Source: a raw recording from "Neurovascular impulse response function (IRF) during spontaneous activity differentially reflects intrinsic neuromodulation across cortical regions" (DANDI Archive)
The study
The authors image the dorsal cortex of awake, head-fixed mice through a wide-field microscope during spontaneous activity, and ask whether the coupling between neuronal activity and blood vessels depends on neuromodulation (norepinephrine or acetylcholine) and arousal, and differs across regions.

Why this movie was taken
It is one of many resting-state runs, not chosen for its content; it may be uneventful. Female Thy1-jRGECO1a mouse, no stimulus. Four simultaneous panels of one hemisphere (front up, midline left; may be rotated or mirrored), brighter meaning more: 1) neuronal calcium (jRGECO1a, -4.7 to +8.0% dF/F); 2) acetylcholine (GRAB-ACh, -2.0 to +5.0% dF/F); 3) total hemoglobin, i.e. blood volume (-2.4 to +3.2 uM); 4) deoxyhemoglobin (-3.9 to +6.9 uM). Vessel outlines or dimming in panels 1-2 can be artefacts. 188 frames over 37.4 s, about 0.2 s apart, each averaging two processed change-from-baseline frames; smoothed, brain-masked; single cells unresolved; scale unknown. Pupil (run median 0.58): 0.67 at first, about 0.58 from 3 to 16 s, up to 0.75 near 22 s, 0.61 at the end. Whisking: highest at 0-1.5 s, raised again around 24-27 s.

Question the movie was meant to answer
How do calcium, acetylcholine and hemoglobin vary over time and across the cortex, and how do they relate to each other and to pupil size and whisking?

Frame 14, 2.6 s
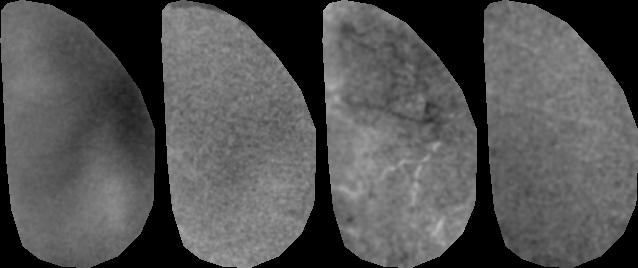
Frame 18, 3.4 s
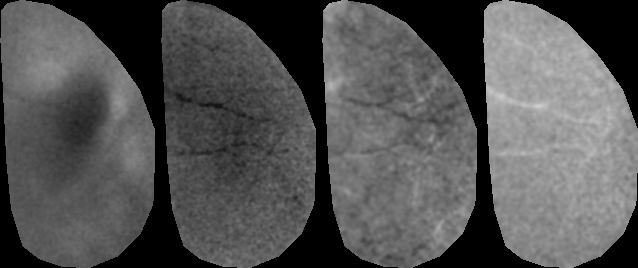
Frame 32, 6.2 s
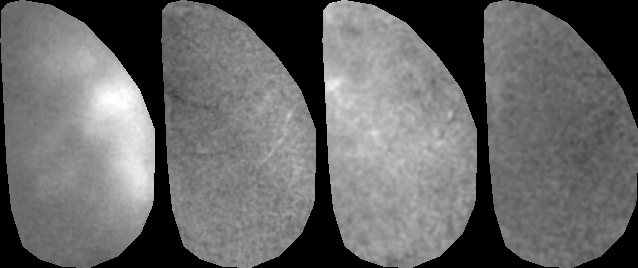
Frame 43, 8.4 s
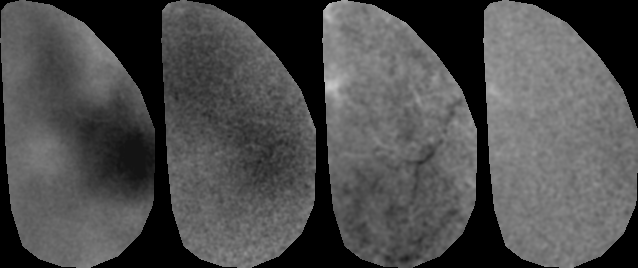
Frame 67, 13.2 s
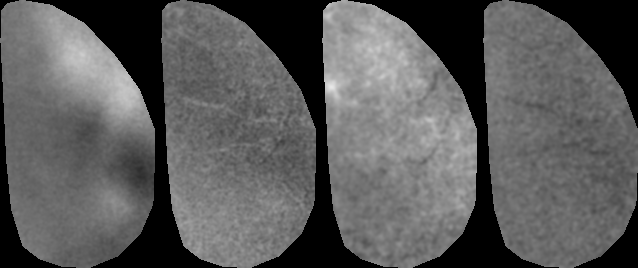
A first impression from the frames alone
Each midline vein reports the oxygen balance of its own territory. Seen: after the posteromedial burst, the second vein and its posteromedial tributary are the darkest deoxyhemoglobin lines at 2.0 s, while the frontal vein is dark only along a short segment. After frontolateral firing and filling, the order reverses: at 24.4 s the second vein and its posteromedial tributary still carry deoxyhemoglobin, and at 24.8 s the frontal vein and its frontolateral tributary are clearly low while the second vein is near tissue level. Known: local hyperemia oxygenates the draining veins. Inference: although tissue deoxyhemoglobin looks nearly uniform, the veins keep regional information, so vein-specific readouts could reveal local coupling that the tissue signal hides. This weakens the view of deoxyhemoglobin as mainly a global signal.

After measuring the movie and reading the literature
Cortical vein branches partly reflect nearby cortex
In resting mice, after the brain-wide swing is removed, 32 of 34 surface vein segments (six recordings, four mice) carried less deoxygenated blood when nearby cortex held more blood, but the cortex itself shows the same regional difference and only 18 of 34 matched their own patch best.

The first reader proposed that veins keep regional information that tissue hides. That part fails. In 3 of 3 clips of this mouse, the tissue's own front-back deoxyhemoglobin contrast follows blood volume more strongly (-0.86, -0.87, -0.57) than the tributary difference does (-0.77, -0.68, -0.21), and the veins add little once it is known. It also fails for one named link: the second midline trunk does not follow posteromedial cortex (+0.06, +0.08, +0.12) but central-lateral tissue upstream (-0.66, -0.67, -0.40).

What is seen is real. Near 2 s, with more blood at the back, the second vein and its posteromedial tributary are low in deoxyhemoglobin while the frontolateral tributary is back at tissue level. At 24.4-24.8 s, after the front has filled, the order reverses. These frames are not clipped. The reversal is clear in tributaries; the trunks move together (r 0.94).

The regional part repeats. With the hemisphere-wide swing removed, 32 of 34 vein segments in six movies from four mice are negatively correlated with blood volume in their own surroundings. Own-minus-other correlation is negative in 6 of 6 movies and in both halves of each. None of 228 sets of lines displaced into plain tissue matched its movie's veins. Calcium about 1.4 s earlier gives the same sign in 29 of 34, more weakly.

Several results limit this. Own territory was the best match in only 18 of 34 veins, and in 1 of 6 in one mouse. One same-mouse clip barely passes the tributary-pair control. A contrast borrowed from another clip reaches -0.54 in one pairing, so few independent events are present. Tributary-to-trunk delays have no consistent sign.

Could processing produce it? Averaging two or three frames, pixel smoothing and 8-bit display blur veins into their flanks and limit timing, but should not give neighbouring veins opposite territory maps (inference). Removing the global trace can push regions into opposition; displaced lines with the same treatment score near zero, and the tributary result survives without it. Clips of 34-42 s, mostly from the half of a run with most pupil variation, may exaggerate such events. Motion was not measured.

Cause is untested. Venous washout after local dilation is the likely account, from known physiology; flow was not recorded, drainage was inferred from distance, and tissue seen through tributaries is not excluded. The nearest paper opened, PMC4517464, already shows draining-vein washout in stimulated mouse whisker cortex. What remains new is the comparison of neighbouring veins at rest. The source paper could not be read. This is a modest new case of known physiology.

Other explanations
1. Both veins follow only the hemisphere, with different gain or delay: about 7% as the whole account. It does describe most trunk signal (87-91% of variance in the main clip). The remainder has territory structure in 6 of 6 movies.
2. Flank subtraction or global regression creates it: about 3%. Global regression pushes regions into opposition and could raise off-diagonal values, but displaced lines had the same treatment and scored near zero, and the tributary correlation is present without it. A purely global vein minus local flank should give the opposite sign (inference).
3. Local tissue seen through the vein rather than carried blood: not excluded for tributaries (about 20% contribution). Trunks follow upstream more than flanking tissue in 6 of 6 trunk-clips.
4. Motion, clipping or spectral crosstalk: about 5%. Clipped frames were excluded; vein and territory pixels differ; calcium agrees weakly. Motion was not measured separately.
5. Slow shared trends with few events: other5's veins correlate -0.50 to -0.54 with the main clip's contrast, and the reverse gives -0.19 to -0.34; the other four swaps stay within 0.12. Time-shift p values are therefore not relied on. Split halves agree in 6 of 6.
6. Reader's stronger claim, veins hold information tissue hides: not supported in 3 of 3 clips. Tissue deoxyhemoglobin contrast tracks blood volume at -0.86, -0.87, -0.57, stronger than the tributary difference; given it, the tributary difference's partial correlation with blood volume is only -0.26, -0.05, -0.03.

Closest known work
Nearest: PMC4517464 (opened, passages). 2D optical spectroscopy in mouse whisker cortex: stimulation lowers deoxyhemoglobin in draining veins ('wash-out in the venous network'), with artery, vein and parenchyma traced separately. Same: local hyperemia oxygenates the draining vein. Left as new here: comparison of several neighbouring veins against several territories at rest.
PMC11931294 (opened, passages): awake mice, whisker vein and large draining vein respond differently to locomotion. Same: vein-specific signals in awake mice. Differs: emphasis on total hemoglobin and locomotion, no drainage territories in the passages read.
PMC4679980 (opened, passages): human resting fMRI; venous voxels mostly carry large-scale oxygenation with little local information. Agrees with the shared trunk signal here.
PMC10592480 (opened, passages): wide-field calcium and hemoglobin in awake Thy1-jRGECO1a mice; local deoxyhemoglobin decreases; no vein analysis in the passages read.
PMC3488699 (opened): nothing relevant in the passage returned.

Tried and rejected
- First script failed on a missing module.
- Transit speed: frontal trunk trails its tributary by 0.29, 0.12, 0.08 s, but the second trunk leads its posteromedial tributary by 0.17, 0.31, 0.10 s; some veins appear to lead mean tissue. No flow speed claimed.
- Posteromedial cortex driving the second trunk: +0.06, +0.08, +0.12, so rejected.
- Veins superior to tissue: rejected.
- Circular-shift p values and territory permutation p values (0.0014-0.05) not relied on: few events, and territories lie mostly along one front-back axis.
- A check and a check differ slightly in masks and excluded frames (own-best in main 5/6 vs 4/6; other4 own-negative 3/6 vs 4/6); a check counts are used.
- Straight bright lines in 16124032 and 16124008 were avoided by eye.

